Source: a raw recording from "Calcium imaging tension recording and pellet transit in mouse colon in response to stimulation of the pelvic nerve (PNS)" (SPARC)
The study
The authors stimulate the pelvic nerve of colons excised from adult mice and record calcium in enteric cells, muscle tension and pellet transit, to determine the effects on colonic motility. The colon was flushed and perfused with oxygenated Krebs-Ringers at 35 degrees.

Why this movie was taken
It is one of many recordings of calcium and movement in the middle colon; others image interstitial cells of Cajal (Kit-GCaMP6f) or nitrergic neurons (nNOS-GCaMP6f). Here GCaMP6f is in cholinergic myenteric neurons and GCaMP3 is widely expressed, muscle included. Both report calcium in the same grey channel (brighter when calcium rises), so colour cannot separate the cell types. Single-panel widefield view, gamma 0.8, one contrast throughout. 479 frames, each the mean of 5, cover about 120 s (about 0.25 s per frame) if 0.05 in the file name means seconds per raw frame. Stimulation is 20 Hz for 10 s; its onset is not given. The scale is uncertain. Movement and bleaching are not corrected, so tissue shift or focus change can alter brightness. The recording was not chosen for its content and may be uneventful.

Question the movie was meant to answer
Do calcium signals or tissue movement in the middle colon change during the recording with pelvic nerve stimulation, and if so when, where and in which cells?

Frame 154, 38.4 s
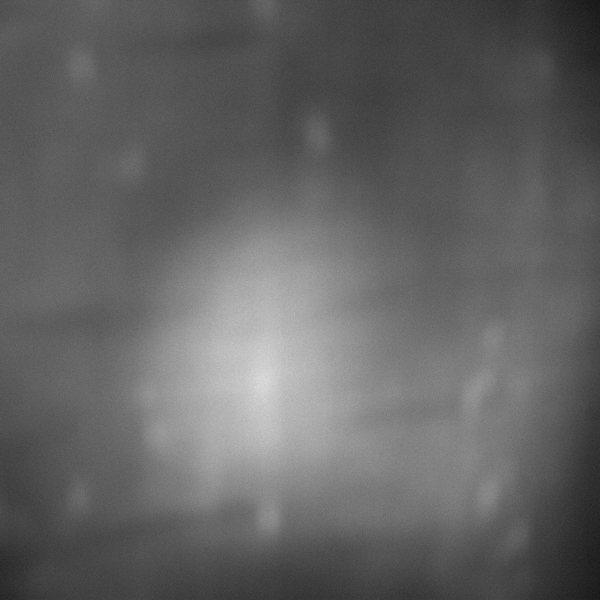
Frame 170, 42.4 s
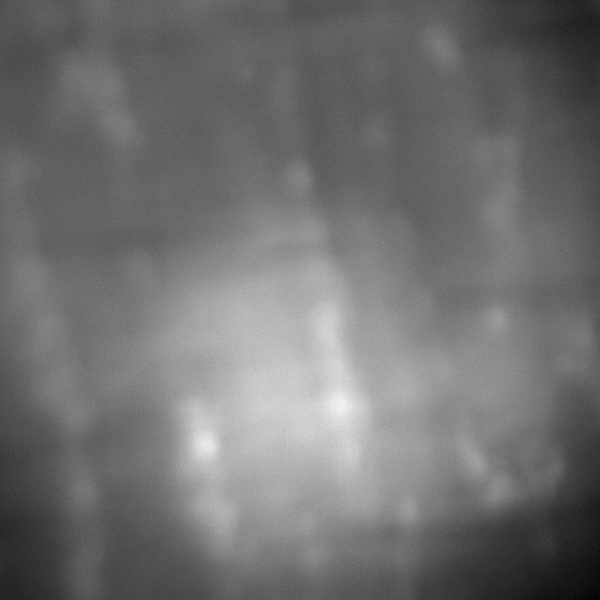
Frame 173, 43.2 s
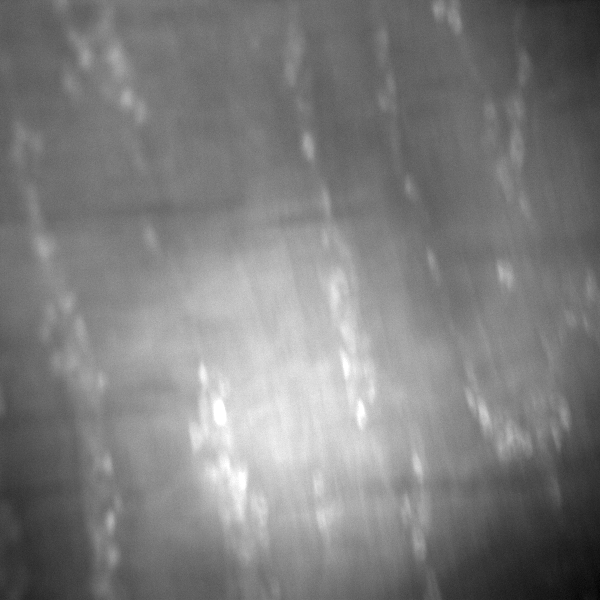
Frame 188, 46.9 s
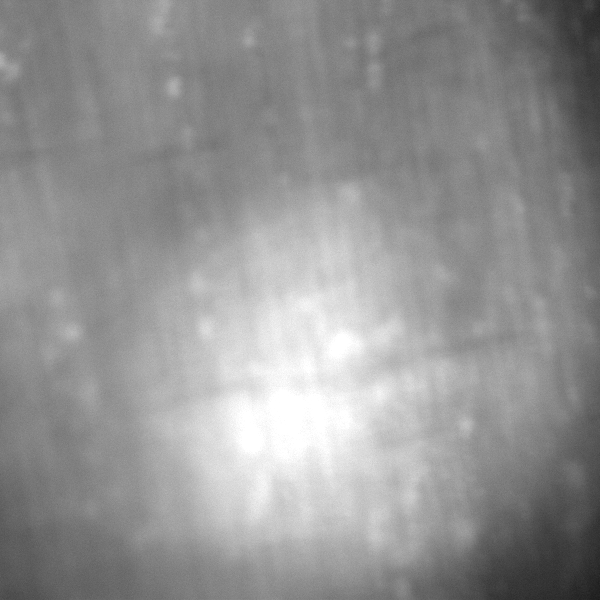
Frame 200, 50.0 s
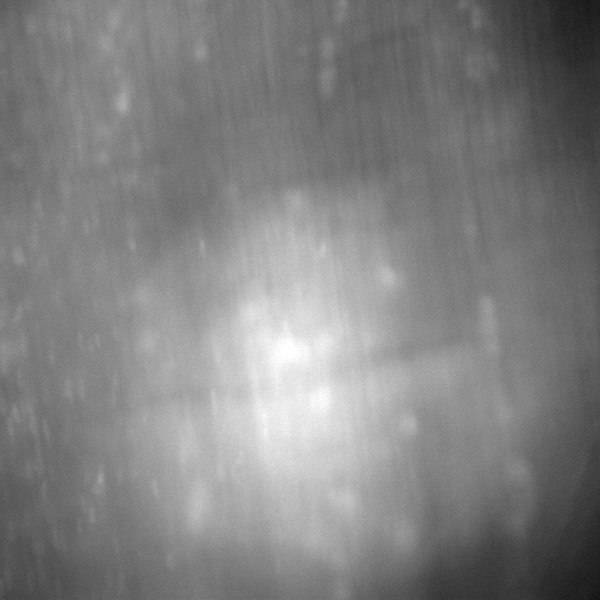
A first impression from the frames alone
The larger calcium step and visible neuronal recruitment may follow the end of the stimulus train. Light peaks first near 39.2 s, dips by 41.4 s and reaches its main peak near 47.4 s; broad soma brightness is clear at 43.2 s. If the 10 s train began near 30 s, as inferred from companion timing, the first peak falls at the end of the train, and the main peak and observed recruitment fall after it. That would resemble an off or rebound response: inhibitory drive during the train could restrain the muscle, or the train could launch a self-sustaining motor complex. Onset is unmarked, and neurons are out of focus from about 37 to 42 s, so recruitment could have begun earlier.

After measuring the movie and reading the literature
Gut muscle lights twice; nerve cells start earlier
In four movies of mouse colon with a 10-second pelvic nerve stimulus, muscle calcium rises, falls back and then rises higher after the stimulus should have ended, while bright nerve cells are already visible before that second rise and, in three of the four, probably before the stimulus ends.

What could not be tested comes first: no file carries a stimulus timestamp, every train lasts 10 s, and no drug or tension record was available. Off versus onset timing, and any mechanism, therefore remain open.

The first reader saw two steps of light in the mouse middle colon, and suggested that the larger step and the recruitment of neurons follow the train. The steps are real. In the main movie the mean goes from 83 to 110 at 39.2 s, back to 89 at 41.4 s and up to 152 at 47.4 s. All 4 of 4 movies with both reporters show this, with peak 2 at 47.4-49.4 s. Undoing the gamma does not move the peaks, frame averaging is far too short to make them, and a nitrergic movie with movement but no muscle reporter lacks them.

PMC11937701, which matches the preparation and protocol, started PNS 30 s into each video. On that nominal 30-40 s clock, the main muscle peak follows the train in 4 of 4.

Recruitment is earlier than first thought. Bright blobs or somata precede the second muscle rise in 4 of 4. Before 40 s they exceed a strict control, pre-stimulus contrast scaled by the peak-1 gain, in 3 of 4; 0607 does not pass except in two frames. In the main movie the blobs link step by step from 38.4 s into sharp somata at 43 s, so the sudden view of somata at 43 s is largely refocusing. The margin there is only 1.3 s, so a small clock error could remove it; 0602, with focused somata from about 36 s, is less exposed.

The point of interest is the trough: muscle light is near base while somata contrast is 73-100% of its maximum, in 4 of 4. Half-fall falls at 39.9 s, SD 0.47 s, yet the decline starts before the nominal end. Inhibition is possible but untested: one nitrergic region of four brightens then, three do not.

The simplest account is known. In PMC11937701 PNS activates early cholinergic neurons within 1 s and evokes a contraction like the spontaneous one, which itself has a first movement, a pause and then circular-muscle calcium. Two details fit less well: longitudinal calcium continued in that pause, and circular-oriented striations light early in 0602. I put 0.65 on an onset-launched contraction, 0.15 on an off response, 0.1 on recruitment only after the train. What remains new is the paired muscle trough and bright neurons in four movies.

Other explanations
1. Off or rebound response, about 0.15. Test needed: different train lengths; not available. FOR: half-fall of peak 1 at 39.9 s, SD 0.47 s, n=4; first rise SD 2.9 s, though one movie (0602, 31.9 s) causes most of that spread; second rise 1.9-4.9 s after the nominal end. AGAINST: decline begins at 37.6-39.2 s, before the nominal end, in 4 of 4; muscle responds during the train in 4 of 4 and blobs in 3 of 4.
2. Inhibitory gap holding muscle down near 40-43 s while cholinergic cells are active, about 0.2, compatible with either timing. Test needed: NOS/P2Y1 block; not available. FOR: low muscle light with bright somata in 4 of 4; one nitrergic region brightens (56 to 82 at 38-40 s). AGAINST: the other 3 of 4 nitrergic regions do not rise then, and tracking and focus limit all four.
3. Movement or focus alone, about 0.05. FOR: peak 1 coincides with a 200-400 px sweep and defocus. AGAINST: nNOS movie moves without such a glow; similar positions at 42.5 and 44 s in the main movie differ greatly in brightness. Some distortion of peak shape is likely.
4. Recruitment only after the train, as first written, about 0.1. FOR: 0607 does not pass the strict control before 40 s; the main margin is 1.3 s on a nominal clock. AGAINST: 3 of 4 movies pass, and 0602 shows focused somata from about 36 s.

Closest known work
PMC11937701 (opened; relevant passages read, not every section): nearest. Same: stimulus, tissue, reporters used separately, PNS-evoked contraction, early neurons within 1 s, two-stage contraction, post-EFS contraction for proximal stimulation. Left as new: simultaneous muscle and cholinergic light under PNS, with a muscle trough near train end while somata are bright. It also says neurons in CAGGS-GCaMP3 alone could not be read validly because of muscle signal, a caution here too.
PMC3796268 (opened, word search only, no match for rebound terms): motor complexes in nNOS knockout; no pelvic nerve train in the abstract.
PMC8355373 (abstract only): about 2 Hz coordinated input along mouse colon; no pelvic train.
PMC6416298 (abstract only): nitrergic tonic inhibition of mouse proximal colon through ICC; a lead for rival 2, not a test.
PMC9837477 (abstract only): sympathetic nerve, guinea pig.

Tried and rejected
Against the reading: 0607 fails the strict blob control before 40 s apart from frames 148 and 150. In 0602 the fine-spot value 17.3 at 34-37 s beats its pre-stimulus maximum 11.3, but not that maximum times the full peak-1 gain of 1.61 (about 18.2); the coarse strict control is passed only from frame 154, 38.4 s. In 0606 muscle striations share frames 152-154, so part of that contrast may be muscle. My first version said somata are brightest in the trough in all four; corrected: trough contrast is 0.83, 0.73, 0.95 and 1.0 of maximum. The same soma was not followed from before to during the event.
Methods dropped: first registration script gave no output; no common single-cell onset near 30 s, some cells brightened at 27.5-31 s; orientation energy too sensitive to motion; motion threshold failed in nNOS and Kit movies; nitrergic traces tracking-limited. Searches found nothing closer.
Processing: averaging of 5 raw frames makes streaked somata and hides sub-0.25 s timing, but cannot make seconds-long peaks; gamma changes size, not timing; widefield summing mixes neurons and both muscle layers, so the mean is not a pure muscle signal.

